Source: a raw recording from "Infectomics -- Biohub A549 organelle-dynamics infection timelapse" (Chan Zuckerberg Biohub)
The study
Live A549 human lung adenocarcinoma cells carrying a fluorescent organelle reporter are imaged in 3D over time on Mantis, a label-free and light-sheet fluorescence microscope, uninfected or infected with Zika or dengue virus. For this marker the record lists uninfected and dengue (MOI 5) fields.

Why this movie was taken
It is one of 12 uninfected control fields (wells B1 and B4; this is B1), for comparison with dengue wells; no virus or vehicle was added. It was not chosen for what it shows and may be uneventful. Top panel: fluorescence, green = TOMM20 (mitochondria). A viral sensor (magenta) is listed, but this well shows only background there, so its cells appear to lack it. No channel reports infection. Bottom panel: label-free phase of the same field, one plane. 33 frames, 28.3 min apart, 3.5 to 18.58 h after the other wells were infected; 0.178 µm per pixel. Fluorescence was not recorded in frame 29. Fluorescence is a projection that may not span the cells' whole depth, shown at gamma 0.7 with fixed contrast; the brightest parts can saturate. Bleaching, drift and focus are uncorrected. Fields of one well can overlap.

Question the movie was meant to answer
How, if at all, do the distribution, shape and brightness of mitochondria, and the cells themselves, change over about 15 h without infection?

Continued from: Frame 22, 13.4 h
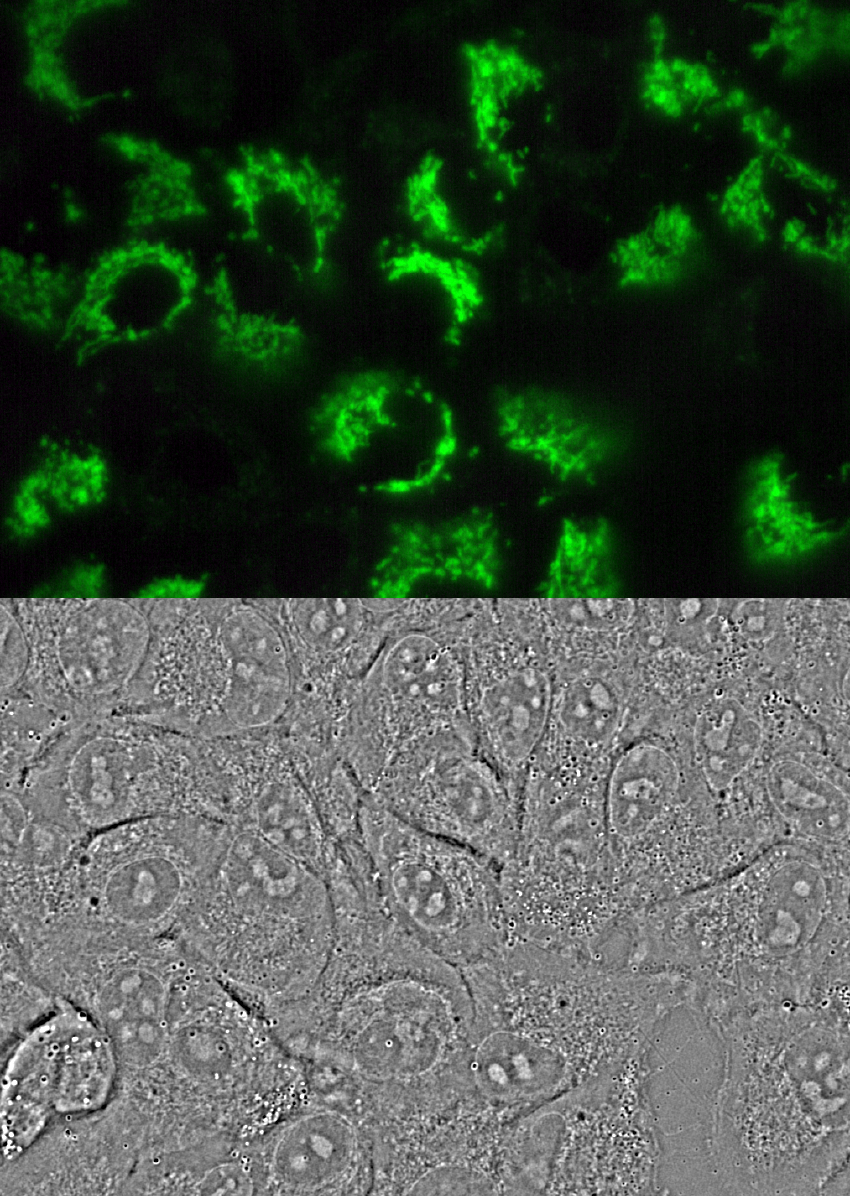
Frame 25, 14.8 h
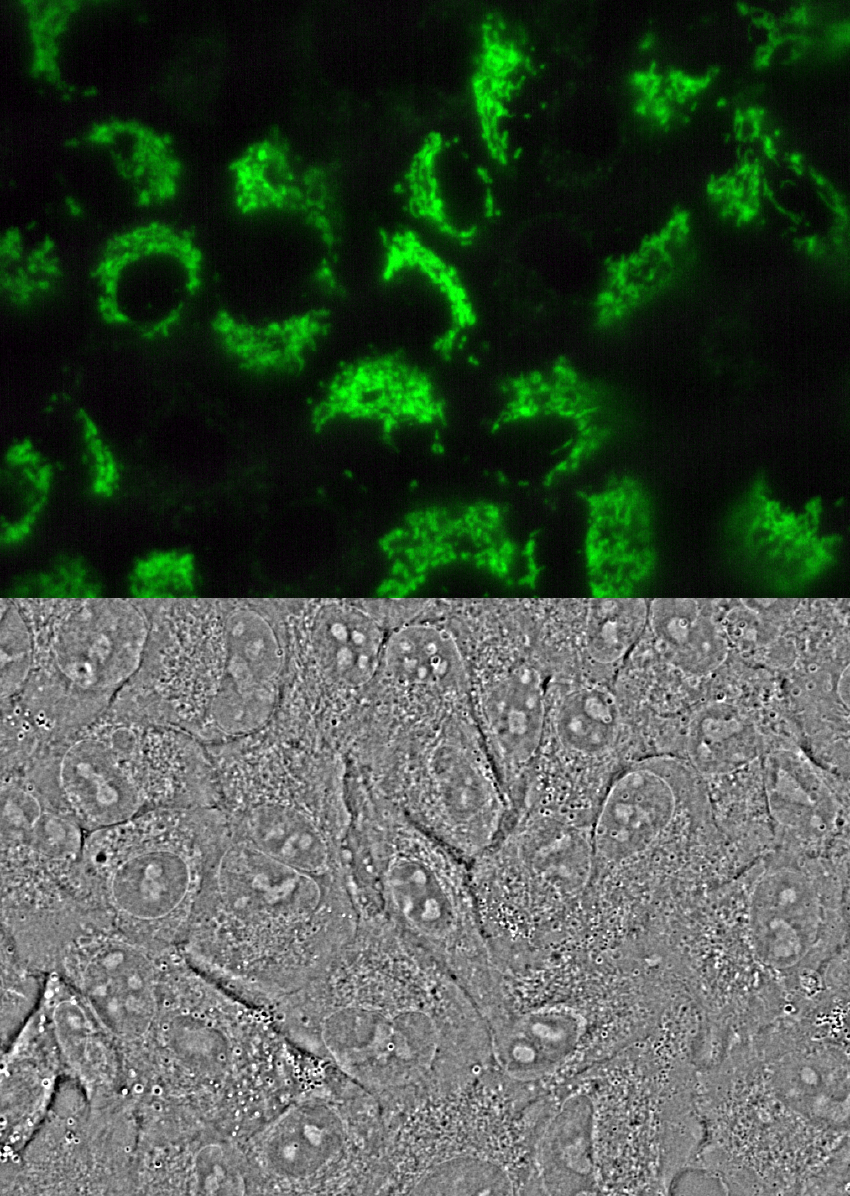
The sheet all but seals its last large gap. Lamellae cross most of the remaining 12 µm by 14.3 h behind a folding ruffle, and by 14.8 h thin cytoplasm covers the centre, with at most a small opening at the field's lower edge.

The lower-left pair comes apart visibly. Dark space separates its two TOMM20 clusters by 13.9 h, and by 14.8 h the shared rounded outline gives way to two narrow cells divided by a cleft, the inner one with a clear nucleus. This strengthens the reading of a completed division followed by slow respreading.

In the cell below the respread daughters, the thin mitochondrial arc breaks into short pieces by 13.9 h and largely disappears, while the main cluster broadens into a cap over the nucleus. Transport, fission or loss from the imaged depth could each contribute. The sister daughter's arch likewise thins along one flank of its nucleus and gathers into a cap at one end by 14.3-14.8 h. The small neighbour above the bright-crescent daughter does the reverse: a thin far arc nearly closes its crescent into a ring at 14.3 h, then partly reopens. Mitochondria thus keep rearranging around nuclei without virus.

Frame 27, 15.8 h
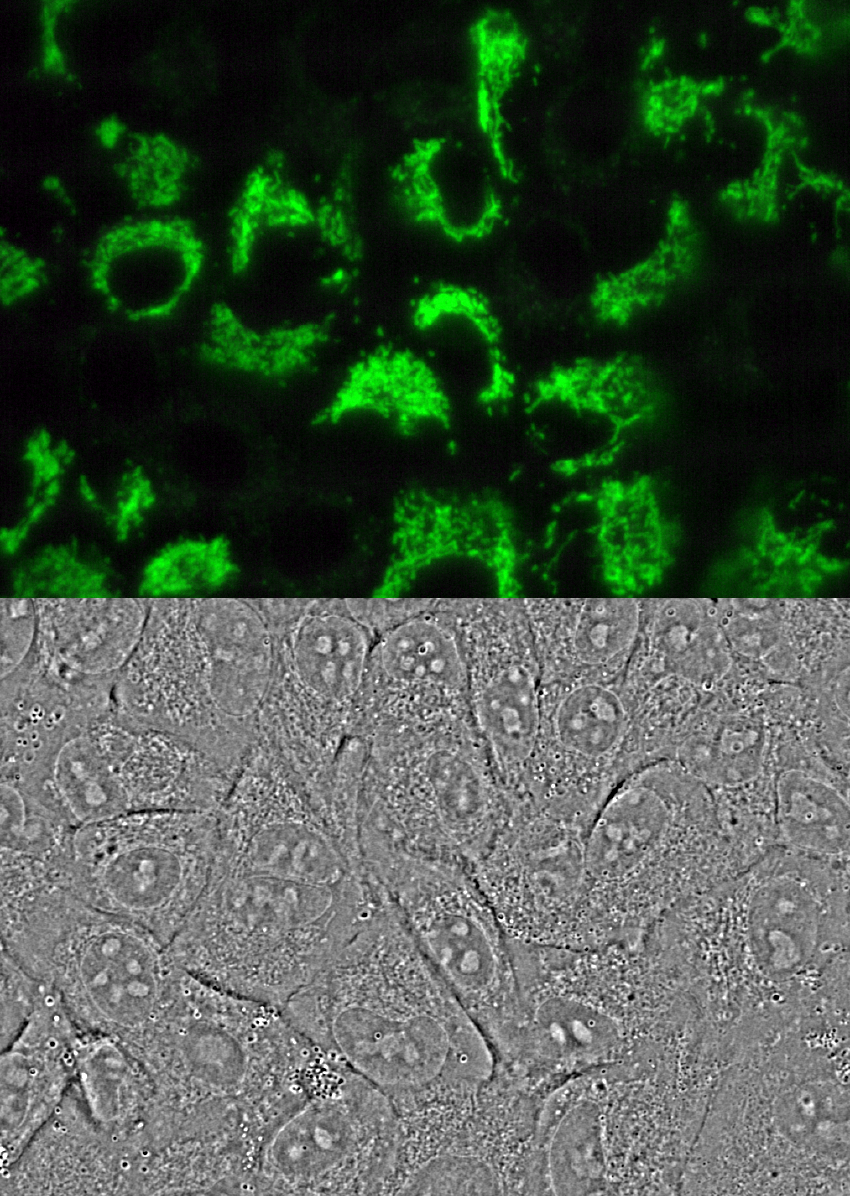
The sheet now looks continuous, with no opening left at the former larger gap and its folding ruffle gone, yet the cells inside it keep moving. The daughter with the bright TOMM20 crescent slides about 14 µm across the substrate between its neighbours, while most nuclei around it shift 2-9 µm. Its crescent starts as a long band and by 15.8 h hooks around the rear and one flank of the nucleus, so mitochondria need not lead a moving nucleus. This weakens the polarity idea further. In its sister, the cap extends down one flank of the nucleus. In the small neighbour, separate pieces give way to a more continuous U around the nucleus, by transport, fusion or re-entry into the imaged depth.

The lower-left pair keeps its cleft. The inner cell's nucleus moves about 13 µm and a nucleus is now visible in the outer cell as well, each with its own mitochondrial cluster, which supports completed division. Near them, vesicles loosely strung along a cell border gather into a tight group, possibly by motor-driven transport. No new rounding or death is evident.

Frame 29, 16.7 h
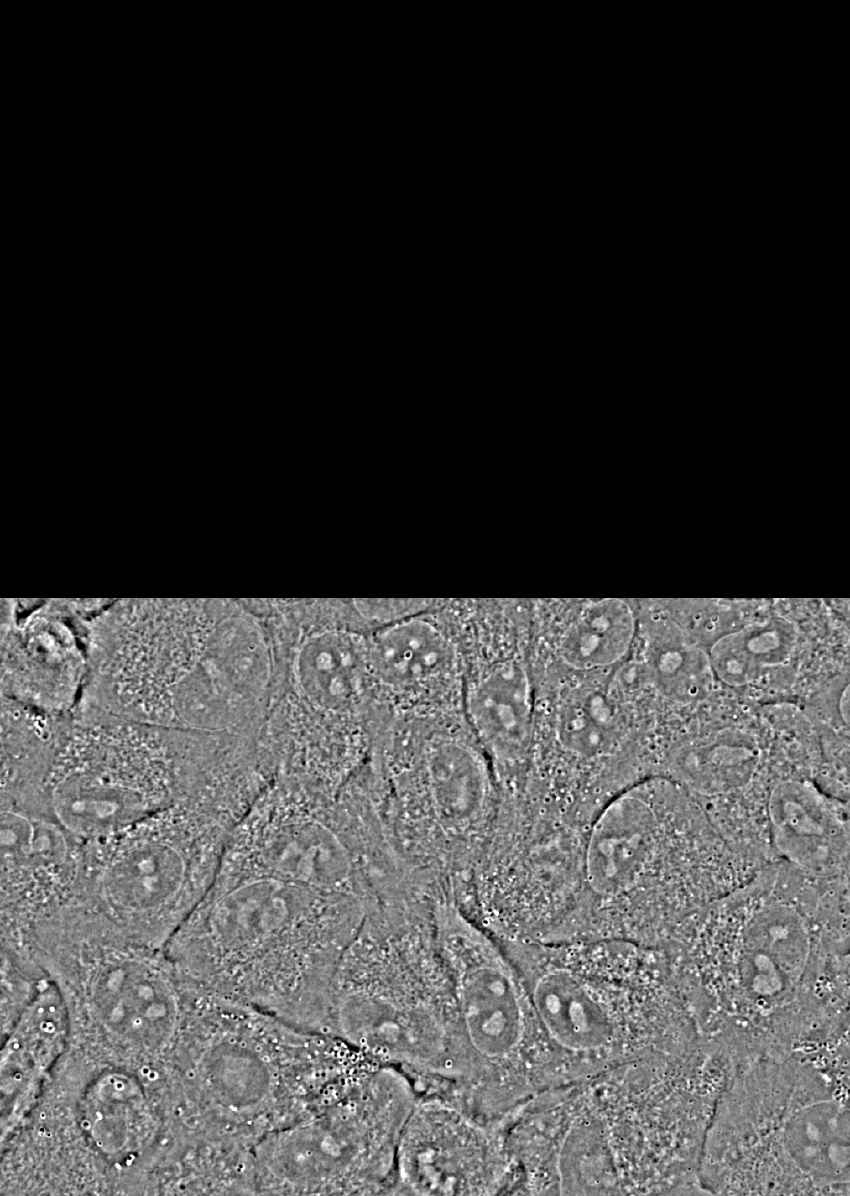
Cells keep migrating within the closed sheet. The daughter followed earlier slides about another 12 µm, mostly after 16.2 h, and tapers behind its nucleus into a fibrous tail, probably as rear adhesions release under actomyosin tension. At 16.2 h its mitochondria still line the rear and one flank of the nucleus, again trailing rather than leading. TOMM20 was not recorded at 16.7 h, so mitochondria cannot be followed further.

Two cells, one at the upper-left corner and one at the bottom centre, thicken and gain sharp borders by 16.7 h. Both could be rounding for mitosis, but crowding or simple contraction is equally possible without visible chromosomes.

The lower-left pair moves apart, with flat cytoplasm now between them, which fits two separate daughters; the inner one remains a compact oval and has not flattened like the earlier daughters, and its nucleus now looks divided into two rounded lobes. The nearby tight vesicle group loosens and strings out along a cell border, so its gathering was temporary.

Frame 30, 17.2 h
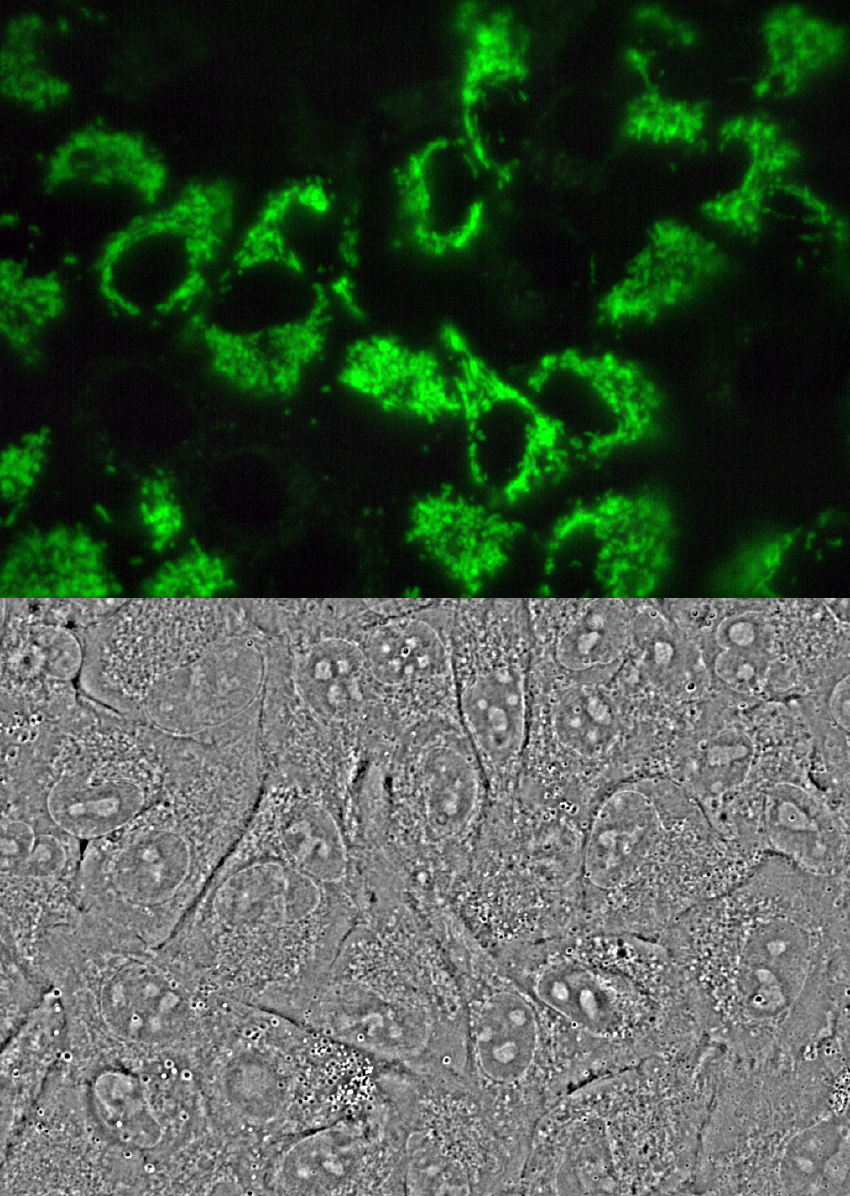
The two cells that had thickened by 16.7 h flatten again, so neither was in mitosis: nuclei with clear outlines and nucleoli are visible in both, and their sharp borders have softened. Brief actomyosin contraction or crowding by neighbours fits better.

The migrating daughter continues, its nucleus moving about 6 µm away from its tail. With TOMM20 recorded again, mitochondria extend behind the nucleus as near-parallel rods running into the tail, while two uneven arms flank the nucleus and leave its front open. Mitochondria therefore still trail. Their alignment probably follows microtubules along the narrowed cell, and the tail is still part of the cell rather than only retraction fibres.

In the lower-left pair, the inner daughter starts to spread at last. Its compact oval border dissolves on one side, around a long nucleus pinched into two lobes, with a small mitochondrial cluster beside it. The nearby vesicles bunch together again, so their grouping is reversible. Elsewhere, mitochondria remain perinuclear rods and grains, with no sign of collapse.

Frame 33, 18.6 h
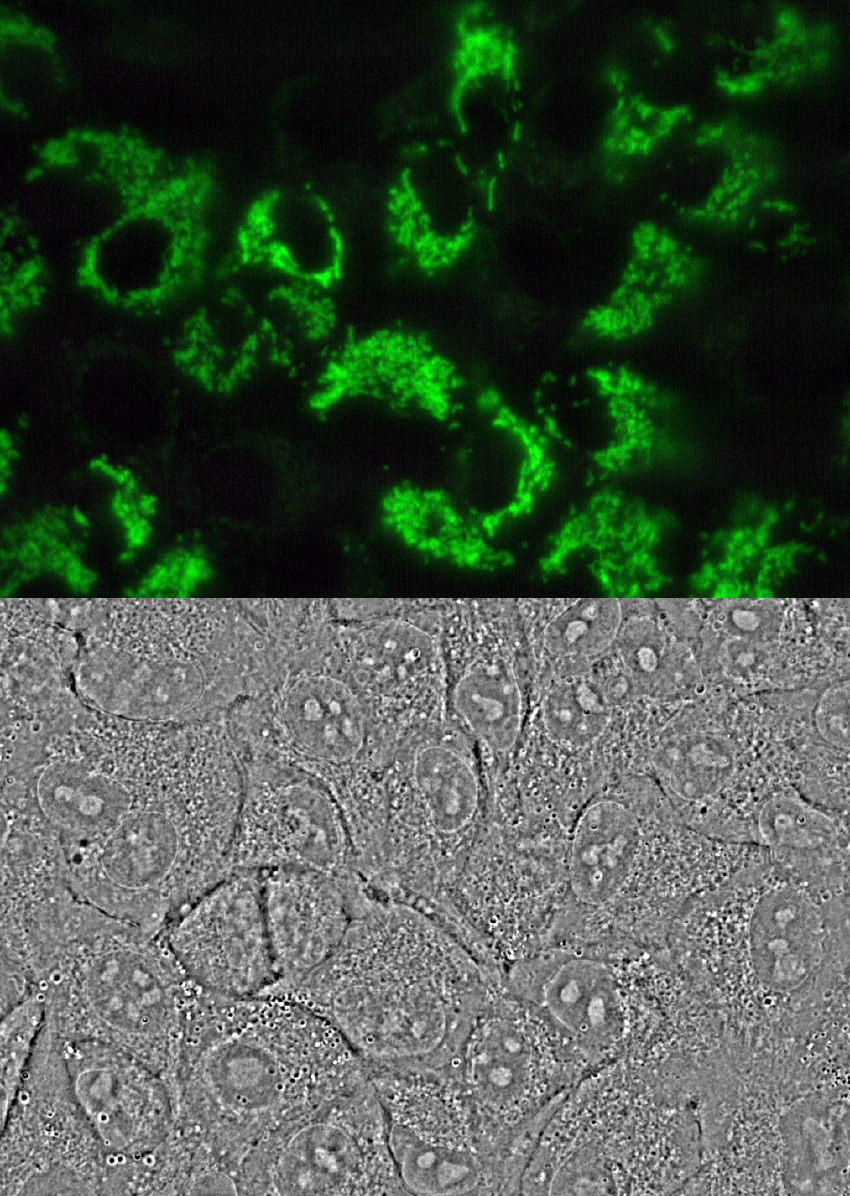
Another cell divides inside the closed sheet. At 17.2 h it is flat, with a nuclear outline but fading nucleoli. By 17.6 h its margin draws in, its nucleoli are gone and its TOMM20 cup reaches further around the nucleus, probably prophase. At 18.1 h it is a sphere about 20 µm across, and the mitochondria have dispersed into dim, separate rods around a darker centre, as when a spindle excludes them. By 18.6 h a sharp partition separates two daughters, each holding scattered mitochondria. The furrow fell between frames. Dimming probably reflects mitochondria spread through a taller cell, partly outside the imaged depth.

The migrating daughter slows to about 5 µm in 1.4 h. Its tail loses the parallel rods, and its mitochondria collect in a crescent along one nuclear flank. The inner lower-left daughter widens but stays small with a defined border, so its spreading is incomplete, and its nucleus remains lobed. Nearby vesicles string out again.

Over 15 h without virus, cells migrated, closed gaps and divided. Mitochondria stayed mainly perinuclear but repeatedly changed shape, so rings, crescents or brief dispersal alone would not indicate dengue.

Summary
Uninfected A549 cells behave as a migrating, dividing epithelial sheet in which mitochondria, outlined by TOMM20, stay close to nuclei. Lamellae, probably driven by actin, seal the left-hand gap by about 7.7 h and the larger one between 14.8 and 15.8 h; cells then keep sliding within the closed sheet, one by about 14 µm in an hour. One cell contracts at 11.0 h, is two cells by 11.5 h and has respread by 13.4 h. Another rounds at 18.1 h and shows two daughters at 18.6 h. Mitochondria reach both daughters each time. A granular cell rounds by 8.2 h and very probably divides too: two bodies with separate mitochondrial clusters lie side by side by 10.1 h, but flatten into two narrow cells only by 14.8 h.

Between divisions, mitochondrial rods and grains shift among crescents, caps and rings within about an hour. Microtubule transport, fission and fusion could produce this, but movement out of the imaged depth could look similar. No definite death was seen.

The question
The movie answers this partly. Distribution changes least: mitochondria remain mainly perinuclear at 3.5, 7.7, 12.5, 15.8 and 18.6 h. Cluster shape changes repeatedly and mostly reversibly, with threads at 7.7 h, a crescent that becomes a ring by 12.9 h and is still one at 15.8 h, and scattered rods in the new daughters at 18.6 h. No lasting network collapse is evident, but dense clusters hide individual organelles, so fragmentation cannot be judged. The labelled area rises from about 8 to 13% of the field, through migration and division and possibly rising expression; two other uninfected fields of this well rise less or hardly at all. Brightness within labelled areas shows no clear trend outside the blurred frames, though focus, bleaching and saturation prevent firm measurement. The cells clearly become a continuous, more crowded sheet. One field without dengue data is only a baseline.

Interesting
1. Mitochondria lead the nucleus in the gap-edge cell (3.5–7.7 h) but trail it in the migrating daughter (15.8–17.2 h). The gap-edge cell's crescent closes into a ring by 12.9 h, well after its gap has sealed. The side they occupy may follow the centrosome, cell shape or contacts rather than travel direction. The contrast is clear, but it rests on two cells. Labelling centrosomes and microtubules while tracking many nuclei would test this.

2. The granular cell stays round for at least 1.4 h before two bodies appear, whereas the other two dividing cells go from flat to two cells within about an hour. Its daughters then need nearly five more hours to flatten, and one has a lobed nucleus from 16.2 h. A slow mitosis with a segregation error could link these: in other cancer lines, cells that missegregate chromosomes spend longer in prometaphase (PMC6359495). Stress is an alternative, and no chromosomes were seen here. Chromatin and membrane markers with a death dye would time anaphase and abscission.

3. Dark spheres in the gap-edge cell suggest macropinocytosis during gap closure. One or two were present at 3.5 h; a larger one appears at 6.3 h after ruffling, several more at 7.7 h behind a large ruffle, and they dwindle by 9.6 h. Their contrast is opposite to that of dense nucleoli, which fits fluid-filled vacuoles. Confidence is moderate because no uptake was traced. Fluorescent dextran, with and without the macropinocytosis inhibitor EIPA, would test it; this baseline uptake could matter when judging dengue entry.

